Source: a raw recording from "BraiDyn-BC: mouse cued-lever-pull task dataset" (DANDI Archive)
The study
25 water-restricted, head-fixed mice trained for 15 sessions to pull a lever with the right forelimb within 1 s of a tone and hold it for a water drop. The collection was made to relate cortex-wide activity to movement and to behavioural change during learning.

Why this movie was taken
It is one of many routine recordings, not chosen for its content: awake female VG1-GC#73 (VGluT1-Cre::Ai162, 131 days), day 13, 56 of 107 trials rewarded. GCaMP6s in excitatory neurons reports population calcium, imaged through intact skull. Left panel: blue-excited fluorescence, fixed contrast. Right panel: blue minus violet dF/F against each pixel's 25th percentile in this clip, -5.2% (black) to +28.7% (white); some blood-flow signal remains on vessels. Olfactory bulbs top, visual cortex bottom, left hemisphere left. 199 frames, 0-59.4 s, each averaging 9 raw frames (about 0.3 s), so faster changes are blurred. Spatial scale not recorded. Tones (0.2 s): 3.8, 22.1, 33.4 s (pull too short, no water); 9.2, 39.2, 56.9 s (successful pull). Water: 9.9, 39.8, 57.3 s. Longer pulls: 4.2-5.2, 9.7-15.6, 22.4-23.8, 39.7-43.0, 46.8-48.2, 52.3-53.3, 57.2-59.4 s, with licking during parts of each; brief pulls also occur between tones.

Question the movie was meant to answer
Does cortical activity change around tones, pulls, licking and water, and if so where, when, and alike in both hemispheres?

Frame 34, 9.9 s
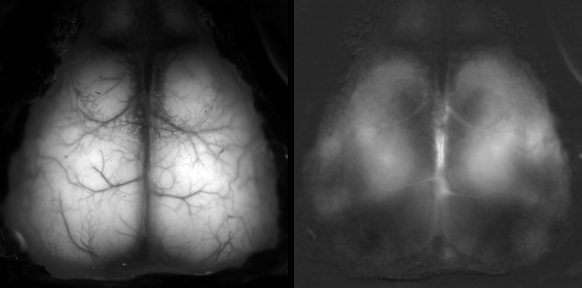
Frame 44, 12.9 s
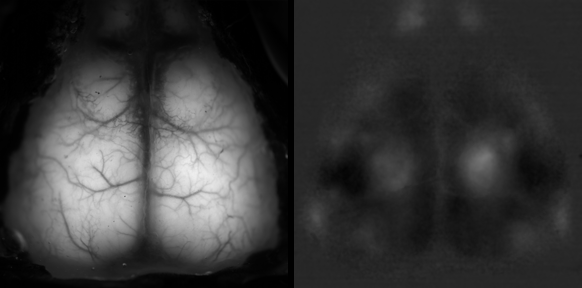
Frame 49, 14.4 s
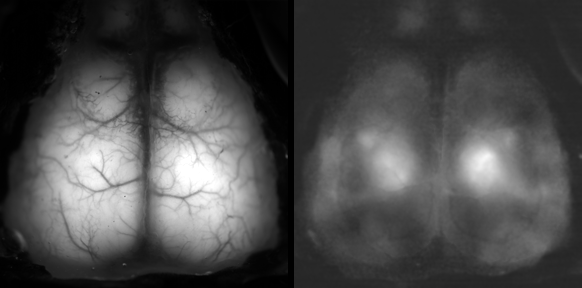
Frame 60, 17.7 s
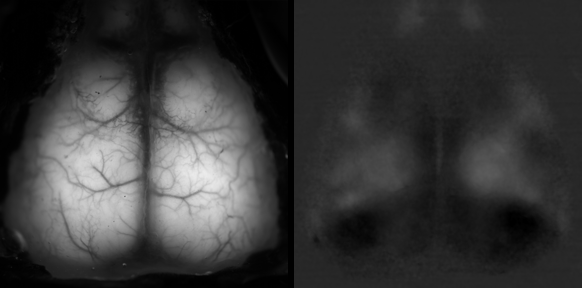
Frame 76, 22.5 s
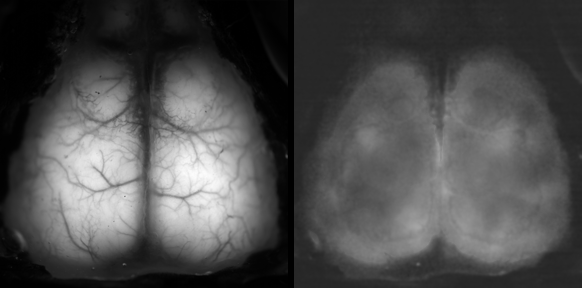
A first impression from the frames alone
The pull pattern leaves holes where the frontal-whisker state lights up, as if two networks alternate. Seen: at 8.4 and 37.2 s, paired medial frontal and lateral foci are active with midline cortex while limb cortex is dark. During pulls (4.8, 11.7, 40.5, 42.3, 59.4 s) limb cortex is strong, but the medial frontal cores and a patch just lateral to the limb core stay low inside brighter surroundings. The lateral patch is darkest at 12.9 s, and both areas are the deepest in the image at 55.8 s. Established: whisker sensory and motor areas are linked within a hemisphere. Inference: the holes may be the same whisker pair, so the pull state would partly be the negative of the other state, through competition or withheld whisking. Area identities are inferred from position, and overlap was judged by eye.

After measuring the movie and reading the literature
Frontal-lateral cortical pair lags, not silenced, during pulls
A frontal and a side patch of mouse cortex that light up together in quiet moments also brightened in all 7 longer lever pulls tested in this movie, but less than nearby limb cortex, so they look like holes without being switched off.

The tests that would name these areas or link them to whisking (whisker mapping, face video, all sessions) cannot be run on these clips, and the test for a lateral hole independent of limb cortex came out negative.

While this mouse waits, a medial frontal pair and a lateral pair of patches can light up together. At 8.4 and 37.2 s they stand 8-12% above baseline with limb cortex 2% below it. During pulls limb cortex climbs to about 25% and the patches look like holes. Are the two states opposites?

The holes are real as relative features: all four patches lie below their surroundings in 7 of 7 longer pulls, and pull maps anti-correlate with the foci map (-0.49 to -0.66). The match is imperfect. Hole centres are displaced, and only 31% of the left lateral focus lies in a hole. When the surround excludes limb cortex, frontal holes persist (26 and 22 of 29 pulls in six movies) but lateral ones fall to 16 of 29 per side, near chance.

Nor are the holes silence. Both areas rise in 7 of 7 pulls here and 23 of 23 in the five movies with licking mice, though only 3 of 6 at rest in another mouse. Raw correlations with limb cortex are positive in six of six movies. After removing the rest of cortex, frontal-limb is mildly negative in four of six, and in this movie depends on the regressor (-0.01 or -0.31).

What holds is the partnership: frontal and lateral patches co-vary beyond rest-of-cortex and limb signals in six of six movies, four mice (0.51-0.85). It is spatially specific in four movies; in two mice other sites couple as well or better.

Processing matters. Averaging nine frames hides fast order, so sequence inside 0.3 s is untested. The percentile baseline is per pixel and cannot make one patch bright at 8.4 s and dark at 55.8 s. Imperfect blood-flow correction (sinus about 25% at pulls) could inflate the common rise. One-minute excerpts give few events.

Preferred reading (inference, about 75%): a known kind of barrel-frontal module rides on a brain-wide pull response and gets a smaller share than limb cortex. The nearest opened paper is PMC5328594, which maps barrel spikes to bilateral barrel and motor cortex; PMC9671502 reports motor inhibition before self-paced pulls; the source reports secondary motor cortex recovering early. Only the relative dip during cued pulls is left as new. Competition or withheld whisking stays possible but undemonstrated.

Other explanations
1. Active competition between a whisker and a limb network (about 12%). For: limb core -2% in 2 foci events; frontal-limb given global negative in 4 of 6 movies. Against: lateral-limb given global is clearly negative in none (-0.18 to +0.62); regressor-dependent; global regression by itself pushes correlations negative.

2. Withheld whisking (about 10%, could add to the best explanation). For: position; frontal falls from 11% at 40.2 s to 5% at 42.3 s while limb stays near 25%. Against: both areas rise in 7 of 7 pulls. Cannot be tested here, as there is no whisker trace.

3. Blood-flow or motion residue. Sinus reaches about 25% at pulls and vessels ring the frontal hole. After sinus regression frontal-limb -0.08, lateral-limb 0.42, frontal-lateral 0.67. The common rise may be inflated, so 'rises in absolute terms' is shown for the corrected signal only.

4. Fixed low gain: rejected; same pixels brightest at 8.4 s, among the darkest at 55.8 s.

5. Contrast with the bright limb core. Explains much of the lateral hole (16 of 29 per side below a limb-free ring), not the frontal one (26 and 22 of 29).

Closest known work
Nearest: PMC5328594 (opened, passages). Barrel-neuron spikes map to barrel plus motor cortex in both hemispheres, cited as a consensus network. Same: bilateral barrel-frontal coupling. Differs: spontaneous, no lever task, no holes. What is left as new: only that this pair shows as a relative dip during cued pulls, a small addition.

PMC9671502 (opened, passages): self-initiated lever pulls, wide-field; motor cortex inhibited from about 5 s before the pull. Same: low limb/motor activity while waiting. Differs: uncued; no frontal-lateral foci in passages read.

PMC5196025 (opened, passages): barrel axons reach a frontal band 0.5-1.5 mm lateral, up to 2 mm anterior; many L2/3 whisker-motor units lower their rate at whisking onset. Supplies the anatomical pair; differs in being single-cell whisking.

PMC12307678 (source, opened): MOs recovers early.

PMC8608657, PMC5798595: search abstracts only, not opened.

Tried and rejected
- Local contrast against a 22 px surround gave strong anti-limb correlations everywhere. Not relied on: limb signal leaks into the surround, and the lateral site was only at the 72nd-96th percentile.
- Limb-free ring over time: contrast coupling 0.61 and 0.54 in this mouse on days 13 and 10, but -0.50 in its pre-training movie and -0.08, -0.03, 0.05 in the other mice. Against a general hole pair.
- Global-signal regression as proof of competition: rejected; induces negative values and changed with regressor.
- Link of foci to the coming tone: 8.4, 21.9 and 37.2 s precede tones by 0.2-2.0 s, three events only; day-10 foci fall between missed tones. Not pursued.
- My first draft's '5 of 5' count for frontal holes: replaced by per-pull counts, since right frontal is below its ring in only 2 of 6 pulls at rest.

